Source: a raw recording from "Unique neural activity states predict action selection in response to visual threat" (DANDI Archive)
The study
The authors repeatedly show behaving adult Drosophila a looming visual object, a model of an approaching threat, while recording calcium signals across the brain by volumetric two-photon imaging. They ask how a visual threat changes activity across the brain and how brain state relates to the action the fly then takes.

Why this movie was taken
It is one fly (fly-227, 5 days old) of a collection recorded in the same way, not chosen for what it shows; it may be uneventful. It is the average of 197 presentations (about every 7.6 s), not a single trial. The view is the central brain with the optic lobes at either side. GCaMP6f brightens with neural calcium. Left: fluorescence, fixed contrast. Right: dF/F against the first 1.5 s, orange up, blue down, black zero, range ±4%. The clip runs 0 to 7 s in 0.1 s steps (71 frames); the loom is on from 2.0 to about 3.0 s, aligned to about 0.5 s. One volume took about 0.53 s, so fast timing is blurred. Signal is averaged over 150 µm of depth; single cells are not resolved. Pixels are 1.31 µm, enlarged from 7.8 µm sampling. Slow drift was removed, motion was not corrected. Faint mottling is photon noise; paired orange and blue edges can be brain movement; an even change outside the brain is probably stray screen light. Fly movements are not in the file.

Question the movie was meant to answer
Does brain fluorescence change around the looming stimulus, and if so where, when and in which direction?

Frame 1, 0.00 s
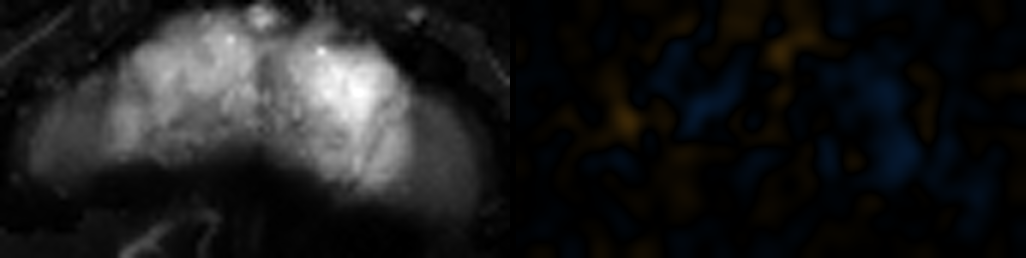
The fly's central brain, flanked by its optic lobes, is idling between threats. From other work, motion-sensitive cells in the optic lobe feed looming detectors such as LPLC2 and LC4, whose axons converge on optic glomeruli in the lateral central brain. There they drive descending neurons, including the giant fibre, that trigger take-off or other evasive actions. Walking, arousal and neuromodulators can also shift activity across much of the brain. GCaMP6f reports the calcium that enters active neurons, so the experiment asks whether an expanding object changes only this visual route or recruits wider circuits, and whether it excites or suppresses them.

At this moment the loom is still 2 s away, and the central neuropils carry strong resting fluorescence while the optic lobes are dimmer. One hemisphere is brighter than the other, which probably reflects indicator level, head tilt or optical access, since raw brightness does not measure activity. Departures from baseline are weak, patchy and of both signs, with no coordinated response; a slightly low patch in the brighter hemisphere is within the baseline window and may be noise. Because looms recur about every 7.6 s, this "rest" follows the previous threat by roughly 5.6 s, so the circuits may be partly adapted.

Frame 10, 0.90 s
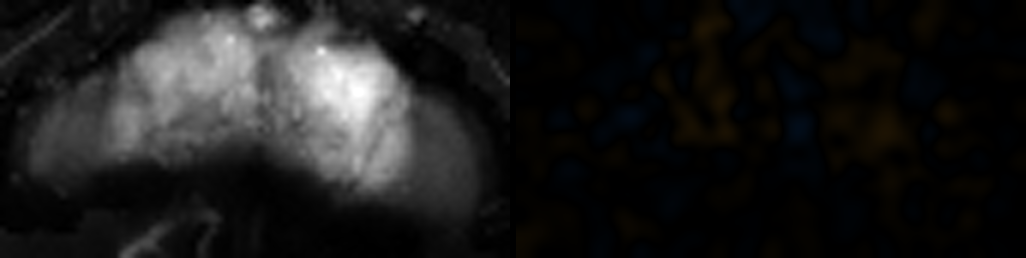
The brain stays at rest, with no coordinated calcium response while the loom is still about 1.1 s away. The low patch in the brighter hemisphere fades over roughly half a second and becomes faintly high by 0.8 to 0.9 s, and a similarly weak rise appears near the midline of the other hemisphere. Both are a small fraction of the ±4% range, and the optic lobes show no consistent change.

This reversal supports the earlier reading of noise or slow wander. Because dF/F is measured against the mean of these same 1.5 s, a region that starts slightly below that mean must lie above it later. A small real upward drift, such as neurons still recovering from the previous loom, is possible but cannot be separated from residual fluctuation here. Averaging 197 presentations should largely cancel spontaneous activity and movements not locked to the stimulus, so this quiet does not mean the fly was inactive. It sets the level of flicker that a loom response must exceed.

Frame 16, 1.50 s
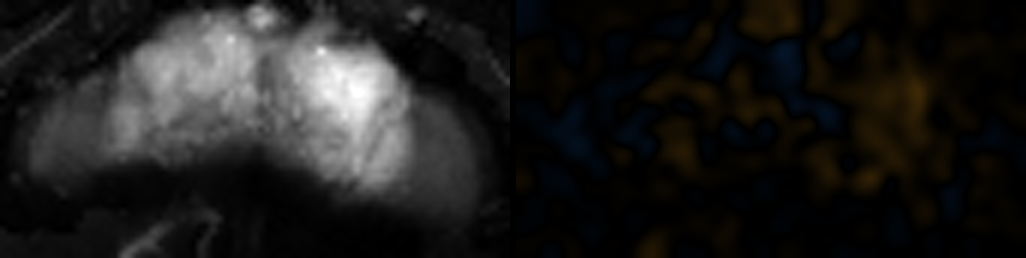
The brain has not yet mounted a clear threat response, but the lateral part of the brighter hemisphere, where the central brain meets the optic lobe, drifts slowly upward. This weak rise builds and merges from about 1.2 to 1.5 s, while a thin strip nearer the midline stays low and the opposite optic lobe dips slightly. The earlier patch in the other hemisphere has mostly broken up by 1.1 s, as expected of noise.

The lateral border is where visual projection axons enter the central brain, so early visual drive is conceivable. Nominal loom onset is still 0.5 s away, but alignment is only good to about that and each volume takes 0.53 s, so some response could be smeared this early. Slow recovery from the last loom or small tissue movement, suggested by adjacent highs and lows, is equally plausible. Anticipation of the regular looms would be a guess. A rise that strengthens after 2 s would favour visual drive.

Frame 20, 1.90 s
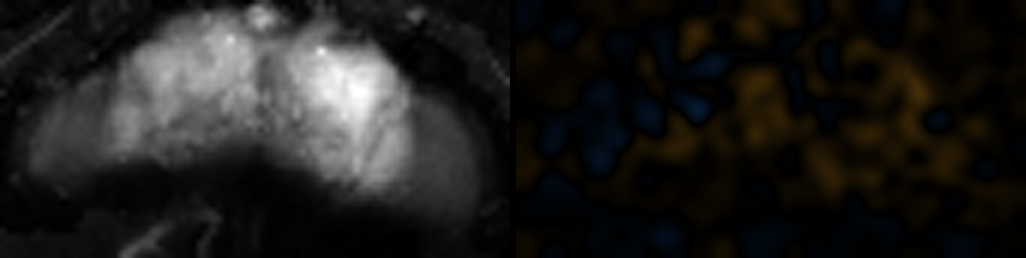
The brain is still waiting for the threat. Nominal loom onset is 0.1 s away, and calcium signals have shifted slightly in a few places without a coordinated response. Medial neuropil near the midline rises gradually from 1.6 s as small weak patches merge, while the low strip beside it in the brighter hemisphere shrinks. The lateral rise in that hemisphere persists and spreads a little ventrally but hardly strengthens, holding near +0.5%, so it gives no added support for early visual drive. The opposite optic lobe, near its border with the central brain, stays slightly low.

All these changes remain a small fraction of ±4%. Patches outside the brain are weaker, with less than half the spread, though dim areas are damped in this map. Averaged over so large an area, photon noise should nearly cancel, so slow wander of the brain's own signal or slight tissue movement explains the lateral rise better. The smooth build-up is weak evidence too, because 0.4 s is less than one volume. The midline rise could also be early response blurred by alignment or slow recovery. If it is loom-driven, it should soon grow well beyond this level.

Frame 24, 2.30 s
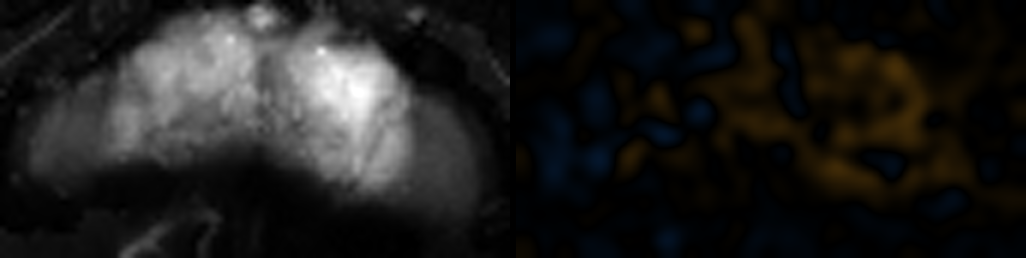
The nominal loom has been on for 0.3 s, and the brain still shows no sharp threat response, only a modest, increasingly coherent calcium rise. In the brighter hemisphere, scattered high patches merge from 2.0 to 2.2 s as the low area between them fills in, while the medial rise extends dorsally. Neither changes abruptly at onset, and both remain well below the ±4% limit, so this looks like a continuation of the earlier drift.

A narrow low strip still separates the two rises and lengthens by 2.3 s, so its earlier shrinkage was not lasting. The opposite optic lobe stays slightly low and the low area spreads laterally, while the nearer lobe hardly changes. This lopsided pattern could reflect one-sided visual drive or suppression, but slight brain tilt or shift could also produce it.

A weak start is plausible: in other work, looming detectors respond more strongly as the object expands, and this interval is shorter than one volume.

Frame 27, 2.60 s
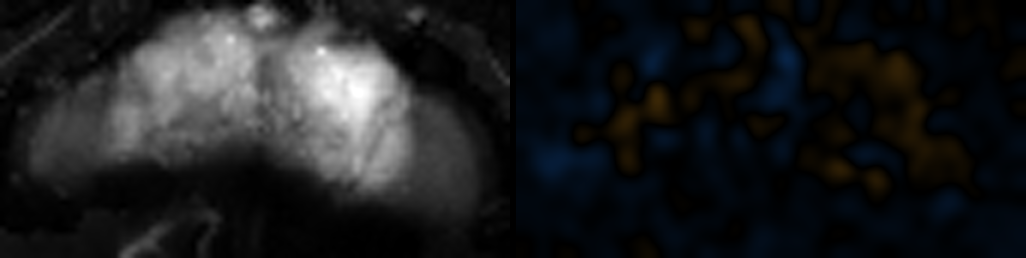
The brain's broad calcium rise is receding while the loom is still expanding, and a first, still marginal rise appears along the visual pathway of the dimmer hemisphere. From 2.4 s the medial rise breaks up and the broad rise in the brighter hemisphere falls by about half, while the low strip between them widens and deepens. The 2.30 s trend towards a more coherent rise therefore did not last, which favours slow wander over visual drive for that signal.

Real suppression is possible, but a faint, fairly even dip also spreads outside the brain by 2.6 s. Less stray screen light, as would happen if the looming object is dark, could explain that dip and would weigh most on dim tissue such as the optic lobes. The stronger strip near the midline needs another cause, perhaps local inhibition or tissue movement.

Against this trend, small high patches strengthen and join in the optic lobe, at its border and in the lateral central brain of the dimmer hemisphere. They reach only about +0.5% in the map, no more than this region's earlier fluctuations, but they line up along the route of visual projection axons. Early visual excitation is therefore possible and unproven, since the change spans less than one volume.

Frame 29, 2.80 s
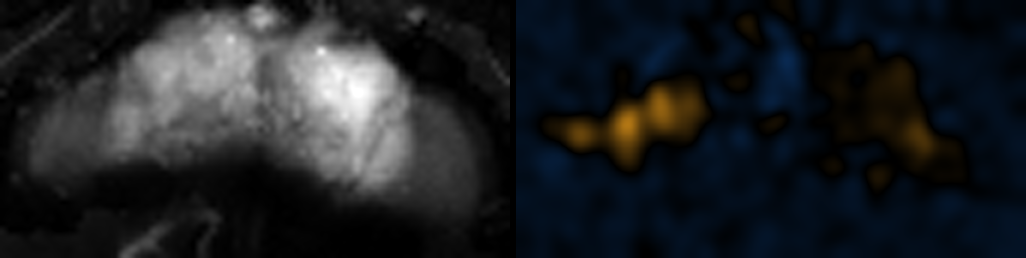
The fly's brain now mounts its first clear response near the loom, as calcium climbs where the visual pathway enters the central brain. In the dimmer hemisphere, the small patches seen at 2.60 s strengthen in place and join into a band from the optic lobe into the lateral central brain. In the map it is strongest at their border, at about two-thirds of the +4% limit. The map damps dim tissue, however: in the fluorescence itself the optic lobe and border each rise about 4% and the lateral central brain about 3%. A weaker focus brightens at the matching border of the other hemisphere, and tissue just medial to it begins to rise too, while the broad dorsal rise there keeps fading.

The steady growth without a matching low edge argues against tissue movement, and the brain shifts by only about 0.1 µm. Visual projection neurons probably drive it, perhaps looming detectors such as LPLC2 and LC4, although their targets could contribute.

The even dip deepens inside and outside the brain, favouring reduced stray light over widespread inhibition, and it may mask some excitation. The left-right difference could reflect loom position or optical access.

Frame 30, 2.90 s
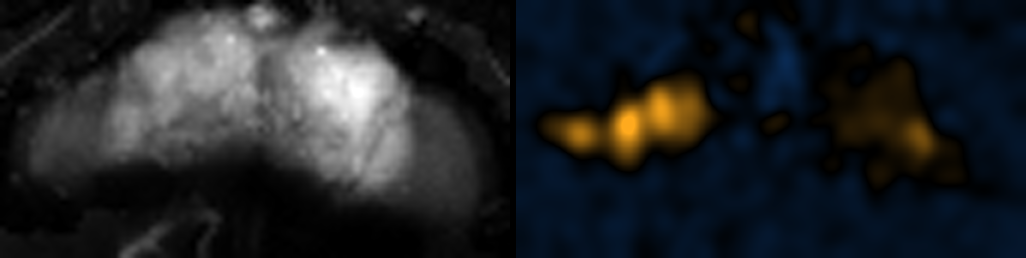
The visual pathway's response is intensifying as the nominal loom nears its end. Calcium rises together in three fixed foci of the dimmer hemisphere: one in the optic lobe, one at its border with the central brain and one in the lateral central brain. The border focus now reaches the map's +4% limit, but the fluorescence itself shows the optic lobe and border both up by about 6.5% and the lateral central brain by about 4.5%. The band brightens far more than it spreads, so the same neuropils are being driven harder rather than activity sweeping across the brain.

The lateral focus may include visual neuron dendrites in the lobula complex, and the medial ones their terminals and targets in optic glomeruli, but single cells are not resolved. Strengthening late in the loom suits neurons driven by fast-moving edges or large size, although calcium accumulation would also build the signal. The foci's order cannot be read within one volume.

The matching border of the other hemisphere also strengthens, to a little over 2%, and tissue medial to it rises in step, supporting a bilateral response. The surrounding dip deepens only slightly while the foci gain more than half, so it does not simply mirror this excitation.

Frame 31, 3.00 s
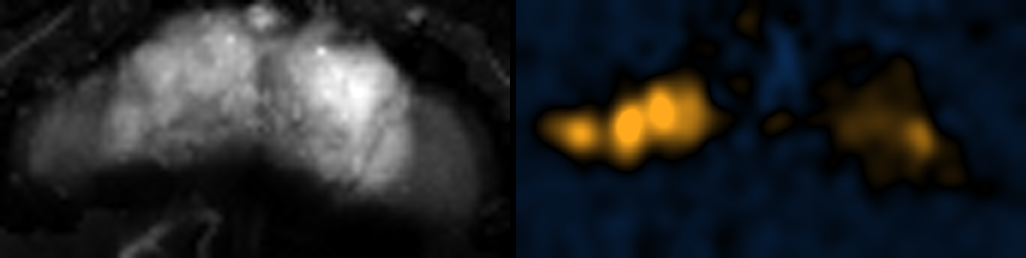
The visual pathway is still gaining calcium as the nominal loom ends, with no sign yet of a plateau. In the dimmer hemisphere the lateral central brain focus joins the border focus at the map's +4% limit, the optic lobe focus comes close to it, and the tissue medial to them also brightens. The foci hold their positions and the band's outline barely widens, so the same neuropils are gaining calcium. The fluorescence itself is not clipped here: optic lobe and border are each up about 8.5 to 9% and the lateral central brain about 6%, so the optic lobe looks weaker in the map mainly because dim tissue is damped there.

Continued firing late in the expansion probably drives this, but GCaMP6f would keep brightening briefly after firing slowed, and volume timing blurs the end, so the rise does not show that neurons are still accelerating. The medial brightening could be optic glomeruli and their targets, or out-of-focus signal from the strong foci.

The other hemisphere's border focus also climbs, by about a third to roughly 3%, and tissue medial to it follows, so both sides are still rising. Its optic lobe shows no increase. The low strip near the midline persists, without excitation of the dorsomedial brain.

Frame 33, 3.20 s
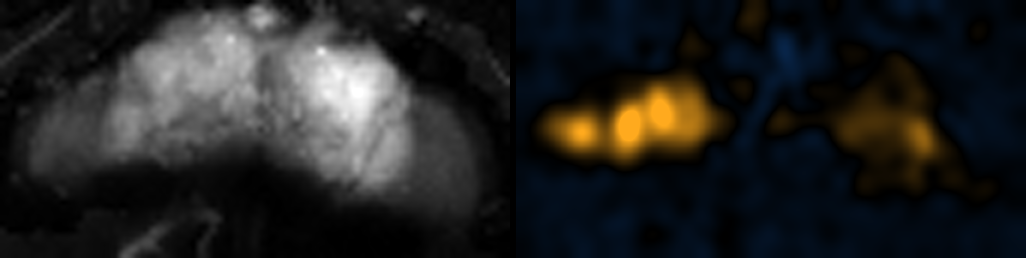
The visual pathway reaches its calcium peak at about 3.1 s, some 0.1 s after the nominal loom ends, and begins to fall. In the dimmer hemisphere the optic lobe and border peak at about 9.5% in the fluorescence itself and the lateral central brain at about 6.5%. In the map the border and lateral foci expand at the +4% limit until they nearly touch at 3.1 s, then shrink. All three peak together within the timing resolution and lose roughly a tenth by 3.2 s. Visual drive has probably weakened now that expansion has stopped, but GCaMP6f and the averaging both blur the turn, which is less than one volume old.

The surrounding dip is deepest at 3.0 s and is now lifting inside and outside the brain, fitting stray light returning after a dark object. The calcium foci fall despite this lift, so they follow their own course.

The other hemisphere's border focus peaks at 3.1 s too, at about 3%, and the weak rise medial to it peaks in step at about 1.4%. That tissue is bright, so stray light changes it by only about 0.2% and cannot explain the rise. The response is therefore bilateral and reaches the lateral central brain on both sides, with the dimmer hemisphere clearly stronger.

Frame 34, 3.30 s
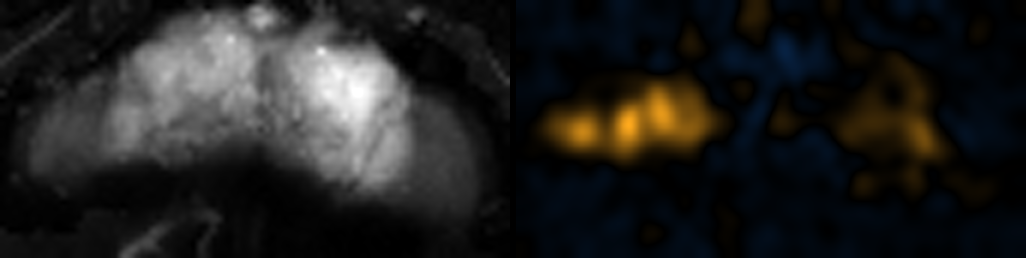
The visual pathway is now clearly past its calcium peak. In the dimmer hemisphere all three foci dim together where they stand, and the tissue medial to them fades as well. Only the core of the border focus still reaches about +4% in the map, with the lateral central brain and optic lobe foci now below it. The fluorescence itself has fallen to about 70% of its peak in the optic lobe and lateral central brain and just over 60% at the border. The surrounding dip is lifting, so returning stray light cannot explain this loss and may hide part of it. That confirms the turn suggested at 3.20 s.

Firing has probably dropped now that expansion has ended, leaving neurons to clear calcium while GCaMP6f releases it over a few tenths of a second. Active inhibition or adaptation could add to the fall, but volume blur hides its true rate.

The other hemisphere falls in step: its border focus loses about a quarter within 0.1 s, and the weak rise medial to it also drops. This shared time course supports one visual drive reaching both sides, although the medial rise is becoming patchier as it fades.

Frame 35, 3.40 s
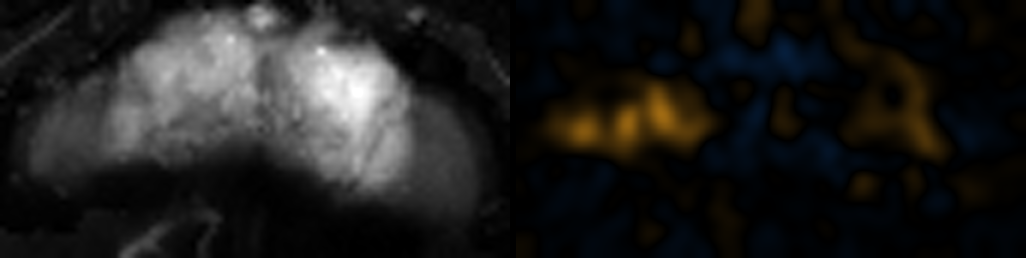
The visual pathway is losing calcium quickly about 0.4 s after the nominal loom ends. In the dimmer hemisphere all three foci drop together in place to roughly half of the ±4% range or a little more, and the tissue medial to them fades too. The lateral central brain looks slightly strongest in the map, but the map damps dim tissue; in the fluorescence itself the optic lobe is still up about 4.5% and the other two about 3.5%. Relative to its own peak the border has fallen furthest, to under 40%, while the optic lobe and lateral central brain keep about half. Faster calcium clearance or an earlier end to firing at the border could explain this, but 0.1 s is under one volume, so the difference may be sampling.

The other hemisphere's border focus and the weak rise medial to it go on falling in step with these, as expected if both sides lose the same visual drive. A thin dorsolateral arc in that hemisphere does not share the fall and holds steady, so it is a separate signal: slower activity, drift or movement. The low area near the dorsal midline grows shallower, so lasting suppression there has no new support. No excitation has spread to the dorsomedial brain.

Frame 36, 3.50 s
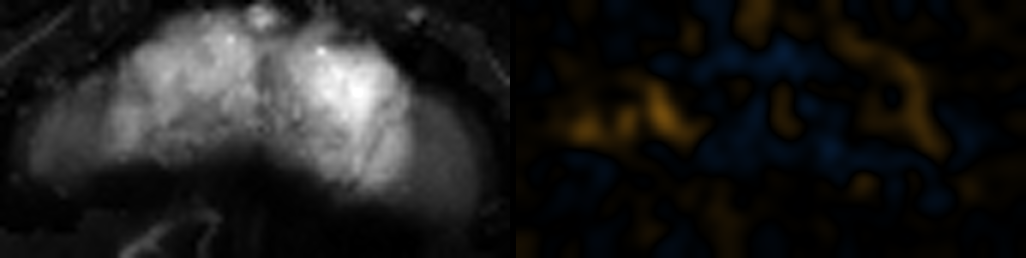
The visual pathway keeps losing calcium about half a second after the nominal loom ends, and its three foci now differ in how much they retain. In the dimmer hemisphere all three fade in place. In the fluorescence itself the lateral central brain keeps about 40% of its own peak, the optic lobe about 30% and the border about 20%. The border again loses most, although this and the previous step fit within one volume. The map makes the lateral central brain look clearly strongest, but it damps the dim optic lobe, which is still up by a similar 2.5 to 3%. Visual terminals or their targets in the central brain may stay active longer than the border, but later sampling of that depth could also explain it.

The other hemisphere's border focus and medial rise weaken further, yet the dorsolateral arc persists and becomes more continuous dorsally. It follows that hemisphere's dorsolateral edge, while low signal spreads medially and ventrally. The brain is moving dorsally by about 0.1 µm, perhaps with the fly's own movement. A rigid shift that small would produce a much weaker arc, so movement in depth, slower neural activity and medial suppression all stay possible.

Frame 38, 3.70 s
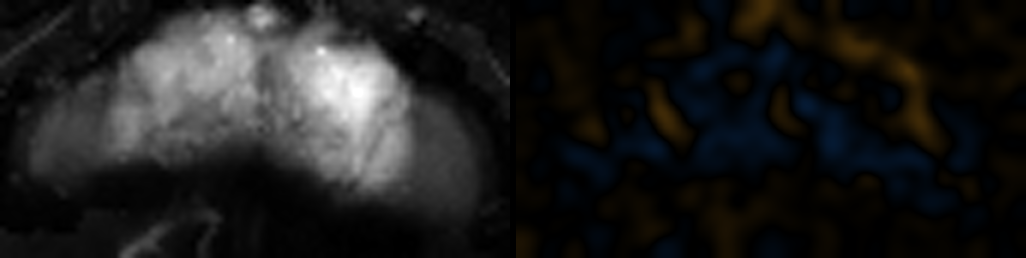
The visual pathway has nearly cleared its loom response about 0.7 s after the nominal end. In the dimmer hemisphere the border focus sinks almost to baseline, the optic lobe focus leaves a faint remnant, and the lateral central brain focus lasts longest, as a thin oblique band that still holds about a fifth of its peak. The earlier rise and fall were almost symmetrical, each crossing half-peak about 0.3 s from the maximum, so the averaging probably shapes the decay as much as GCaMP6f does. The rapid return still argues against sustained firing in most of the pathway.

The surviving band could be visual terminals or targets that fire longer. Yet low signal now fills in on both its sides and ventral to the border focus, so tissue movement may shape it too. Slight post-response suppression is possible but unproven.

The other hemisphere's dorsolateral arc grows slightly instead of fading and keeps its low flanks, while low signal consolidates across the medial and ventral brain. Its different time course separates it from the visual response and still suits movement or slower activity.

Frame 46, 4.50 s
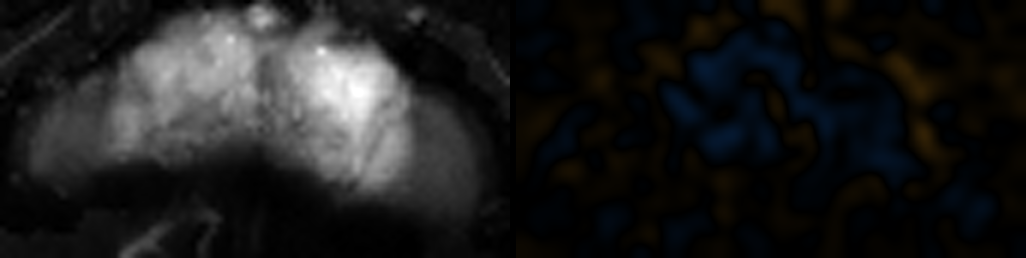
The visual pathway has finished its loom response, about 1.5 s after the nominal end, and the central brain now sits slightly below baseline. In the dimmer hemisphere the optic lobe focus is back at baseline by about 3.9 s, leaving only a small weak spot medial to it until about 4.3 s. The lateral central brain band narrows until 4.2 s and is replaced by low signal by 4.4 s. Its slow end could reflect longer firing in visual terminals or targets, but neighbouring low signal leaves tissue movement possible.

The low signal moves rather than simply deepening: it fades laterally, then gathers in the medial dimmer hemisphere and, from 4.2 s, fills much of the brighter one. This spans more than one volume, so sampling alone is an unlikely cause. Mild suppression or lower arousal after the threat could produce it.

The brain does shift: it moves dorsally by up to about 0.2 µm at 4.0 s and has partly returned by 4.5 s. That accounts well for the high rim on the dimmer hemisphere's dorsal edge. The other hemisphere's dorsolateral arc strengthens until 4.0 s and halves by 4.4 s on the same schedule, but it is several times too strong for this shift alone, so movement in depth or real activity may contribute.

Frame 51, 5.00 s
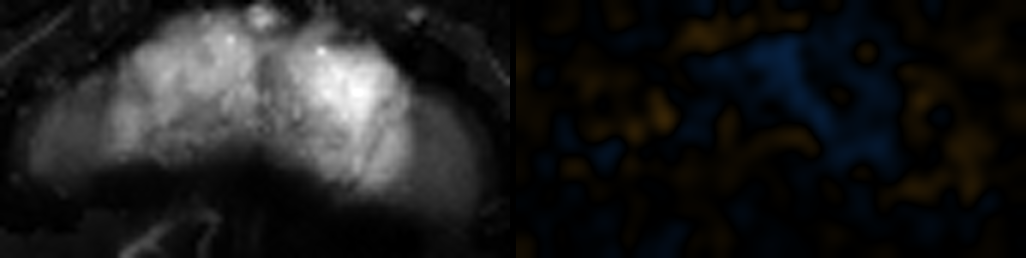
The central brain's small dip below baseline is shifting again about two seconds after the loom, while the visual pathway stays without a clear response. In the dimmer hemisphere the ventral low area clears by about 4.7 s. The dorsomedial one persists and, from 4.9 s, low signal deepens in an oblique band crossing the midline into the brighter hemisphere. Quieter medial circuits could do this, but the band does not follow the earlier visual foci.

A weak high rim along the dorsal edge of the dimmer hemisphere grows as the low beneath it deepens, and a high arc forms ventral to the band. Such paired edges suggest tissue movement, yet the dorsal displacement present at 4.50 s has relaxed to a few hundredths of a micrometre, so an in-plane shift no longer accounts for them. Slow wander, movement in depth or local activity remain.

Faint high patches gather from 4.7 s in the lateral central brain of the dimmer hemisphere, near the earlier response. Renewed activity there is possible, but they are far weaker than that response and patchy, and the interval spans about one volume.

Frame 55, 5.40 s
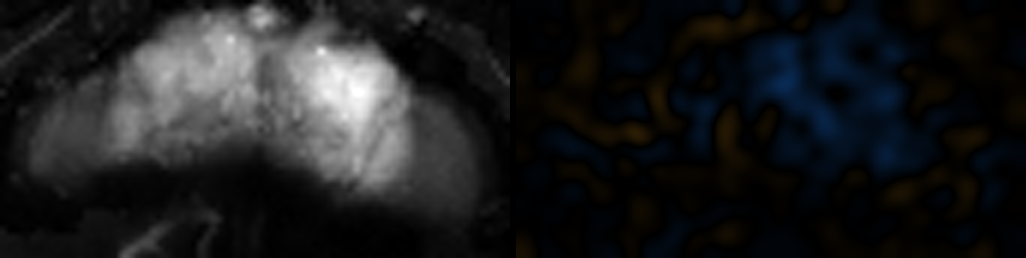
The brighter hemisphere's central brain is settling into a broader, more even calcium dip about 2.4 s after the loom, with no renewed visual response. From 5.1 s the low area fills in: small high spots inside it fade, the high arc ventral to the oblique band breaks up by 5.3 s, and the high patches at that hemisphere's lateral border shrink. The deepest part hardly changes and remains a small fraction of the ±4% range.

The dip now behaves as an overall fall in brightness of about half a percent, and displacement stays within a few hundredths of a micrometre, so in-plane movement explains little of it. A mild fall in ongoing activity becomes more plausible, perhaps from lower arousal or less walking, since walking raises activity across much of the fly brain in other work [PMC10168698, PMC6395010]. Slow drift remains possible. The dimmer hemisphere keeps its weak dorsal rim without measurable displacement, so the rim's cause is open.

The faint lateral patches in the dimmer hemisphere thin into broken lines, arguing against renewed visual activity. Because presentations repeat about every 7.6 s, the dip should return to its 0 s level soon after the clip ends, whether it is a loom effect or leftover slow fluctuation.

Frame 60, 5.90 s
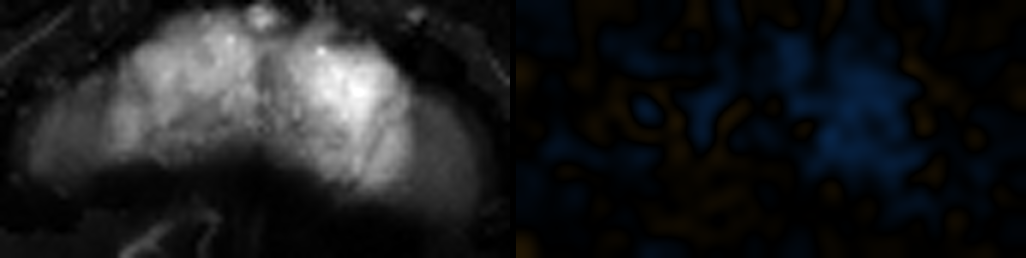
The brighter hemisphere's central brain stays slightly below baseline about 2.9 s after the loom, but its calcium dip is shifting laterally rather than recovering as a whole. The dorsomedial part weakens from 5.5 s, and a small high spot opens beside the midline by 5.7 s. The lateral part fills in evenly up to the border with the optic lobe, without becoming much deeper. Medial circuits may be returning to rest sooner than lateral ones, although drift at this small amplitude could look the same.

The dimmer hemisphere's dorsal rim fades steadily and is lost by 5.9 s, with weak low signal taking its place. The dip outlasts the rim and brings almost no displacement with it, so tissue movement stays a weak explanation, and reduced ongoing activity a somewhat better one. One-sidedness still argues against a simple brain-wide drop in arousal.

Neither visual pathway shows renewed excitation.

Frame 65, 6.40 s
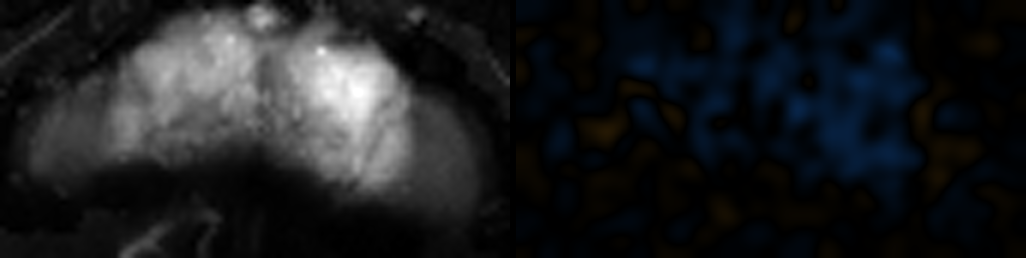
The central brain's dip below baseline now reaches further medially and is less even, about 3.4 s after the loom. In the brighter hemisphere the lateral low area breaks into patches from 6.2 s without deepening overall, while weak low signal joins across the midline into the dorsomedial dimmer hemisphere. The high spot beside the midline fades by about 6.1 s, so my 5.90 s idea that medial circuits were recovering first looks wrong.

Spread into both hemispheres makes a shared drop in ongoing activity or arousal somewhat more plausible, though slow drift could do the same. The looms' roughly 7.6 s rhythm adds a clue: the low patch at 0 s in the brighter hemisphere may have been the tail of this dip, recovering from the previous loom, rather than the noise I favoured at 0.90 s.

Weak high patches grow near both borders with the optic lobes, close to the earlier visual foci. They are far fainter than the loom response and lie beside low signal, so renewed visual activity is doubtful.

